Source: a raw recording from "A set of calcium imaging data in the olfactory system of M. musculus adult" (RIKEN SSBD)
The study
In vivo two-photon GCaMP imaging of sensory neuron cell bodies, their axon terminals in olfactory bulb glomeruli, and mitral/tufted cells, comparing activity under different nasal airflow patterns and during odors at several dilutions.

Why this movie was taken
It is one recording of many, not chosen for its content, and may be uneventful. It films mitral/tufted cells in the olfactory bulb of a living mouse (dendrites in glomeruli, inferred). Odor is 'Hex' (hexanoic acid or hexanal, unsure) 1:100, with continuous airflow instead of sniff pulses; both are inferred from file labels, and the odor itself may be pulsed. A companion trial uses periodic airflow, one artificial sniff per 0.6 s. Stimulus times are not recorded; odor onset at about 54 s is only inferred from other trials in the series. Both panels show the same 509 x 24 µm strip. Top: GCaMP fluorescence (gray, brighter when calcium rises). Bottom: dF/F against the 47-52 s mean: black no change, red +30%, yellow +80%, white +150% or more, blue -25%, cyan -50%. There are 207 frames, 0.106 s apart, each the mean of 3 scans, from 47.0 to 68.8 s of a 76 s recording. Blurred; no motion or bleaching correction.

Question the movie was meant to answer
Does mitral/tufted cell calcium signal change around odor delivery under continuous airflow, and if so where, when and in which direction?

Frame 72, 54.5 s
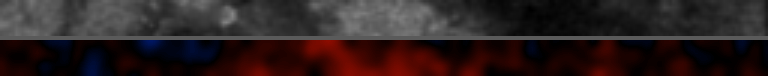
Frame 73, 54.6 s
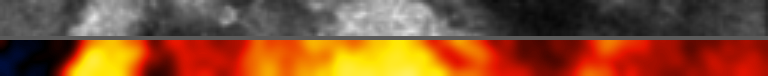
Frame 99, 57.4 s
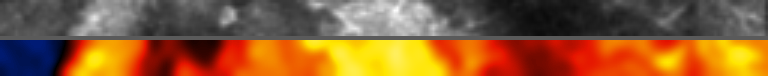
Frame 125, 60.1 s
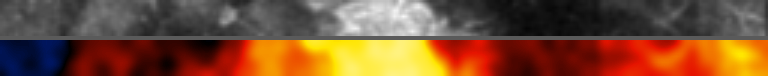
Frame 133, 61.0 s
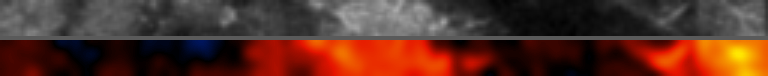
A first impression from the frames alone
The order of glomeruli at onset differs from the steady phase order, so the far-right 'lead' may be a long lag. At 54.6 s the inner left and central tufts are already near +80% while the far-right dendrites are only weakly raised. In the notes the inner left peaks first, at 54.7 s, and the far right reaches +105% at 54.8 s. In later cycles the far right peaks 0.1-0.2 s before the centre and the inner left about 0.2 s after it. With a 0.6 s period, a lead of 0.15 s cannot be told from a lag of 0.45 s. The far right's late start and late shut-off fit a long lag, and the inner left appears to slip from early to late. This could reflect a latency that grows with adaptation, an OFF-like response, or recruited inhibition. The timing is observed; the mechanism is a guess.

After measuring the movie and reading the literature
One bulb patch drifts out of step during odor
In both recordings of one strip of a mouse's olfactory bulb, one patch begins odor pulses slightly after its neighbours but within about two seconds peaks before them, and another becomes late after the first pulse; the timing change is clear, but its cause is not.

The tests of mechanism divided, so they come first. For the far-right patch, a model in which excitation fades and a pulse-locked dip takes over fits best in the main trial, but a model of simple phase advance fits best in the companion trial. An earlier argument from the straightness of the phase path failed its control and is withdrawn. Sensory-terminal imaging, recorded valve times and varied pulse periods would be needed and cannot be had here.

What is seen is firm. In 2 of 2 trials of one strip, the inner left and centre rise together at odor onset and the far right follows by 47-65 ms. Over about two seconds the far right moves to peak 0.11-0.16 s before the centre, a shift of its own of -0.22 and -0.15 s. The inner left makes one long first interval, 0.83 and 0.77 s, then keeps the 0.6 s rhythm, late relative to the centre.

The first reader suspected that the far-right lead is really a long lag. A lag that lengthens gradually is not supported: no interval is long and such a model fits badly in both trials. The weaker form, that each late peak belongs to the previous pulse, remains possible. After inner left, left-mid and R1 have stopped, the far right rises once more, by 19 baseline SD in the main trial and 6 in the companion. In the main trial five other patches also rise, though much less, so an odor-off or airflow transient may contribute. The two-component model predicts this unseen ending better than the advance model in both trials, but poorly in the main one. The far-right amplitude dips and recovers during the phase change in the main trial only. I put recovery from pulse-driven dips at about 45% and true advance at about 35%. For the inner left, a latency lengthened by adaptation or inhibition is likelier than not, untested.

Could processing have made this? Averaging three scans limits onset timing to interpolation, but cannot readily create a 0.15-0.2 s phase change; fixed-latency simulations did so only where late pulses had nearly vanished. The excerpt includes onset and offset. Motion and saturation do not affect the far right.

The nearest paper opened shows glomerulus-specific facilitation, adaptation and suppression across inhalations. What is left is a change of peak order within one train, in two patches of one strip. The probable source paper could not be opened and may plot these traces.

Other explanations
1. Phase advance of one FR component, for example response truncation with adaptation (about 35%). For: short intervals; best BIC in per. Against: worse BIC in con, amplitude dip in con, final peak without a detected eleventh pulse.
2. First reader's gradual lengthening to a 0.45 s lag (about 5%). Against: no long interval; lag model much worse in both trials (BIC -120 and -124). For: it had the lowest held-out end error in con (0.56), though its fit was poor.
3. Fixed latency with decay differences or 3-scan averaging (about 5%). Fixed model: BIC -129 and -149. A simulation gave drifts to -0.23 s, but only with slow decay, 1 s adaptation and a tonic part, where late pulses have nearly vanished by construction.
4. Airflow or valve transient at odor end as the cause of FR's last peak (about 20% for that peak). For: shared rises in con; airflow-driven phase altered after odor in per. Against: FR's rise is about five times larger than the next and continues its 0.6 s series. It cannot cause the earlier phase change.
5. Motion or saturation: excluded for FR.

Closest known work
Nearest: PMC8059884 (opened). Glutamate input to mitral/tufted cells facilitates, adapts or is suppressed over successive inhalations, differently by glomerulus and odor, decorrelating the pattern; biphasic in 3.5% of pairs. Same: glomerulus-specific change with repeated sampling. Left as new: within-cycle peak order changing over about 2 s of one train, in 1 strip and 2 trials.
PMC4672005 (opened): by the seventh sniff, excitation is delayed by a median 4.1 ms (15.3 ms for sharp responses). Same direction as IL; IL's shift is at least ten times larger, in calcium.
PMC6597857 (opened): phasic inhalation-linked suppression seen in GCaMP6f; single-inhalation averages.
PMC7378796 (opened): sniff-locking, and reported phase advance of mitral cells during odor; not followed cycle by cycle in the passages read.
PMC3610170 (opened): apparent offset responses can come from sniffing; warns of unmeasured airflow.
PMC6397952 (abstract only): some responses prefer concentration decreases, OFF-like.

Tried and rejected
Complex-path straightness as evidence for two components: withdrawn, a constant-amplitude arc gives 0.945-0.956. An eleventh peak special to FR: narrowed, other patches rise too in con. Gradual lag and fixed latency: poor fits in both trials. Motion and saturation: excluded. Colour panel decoded separately gives the same onset order. Deconvolution, tau 0.2 s: order persists by eye. Fixed lead from airflow alone in per: FR only +0.027 s from C before odor and +0.013 s after.

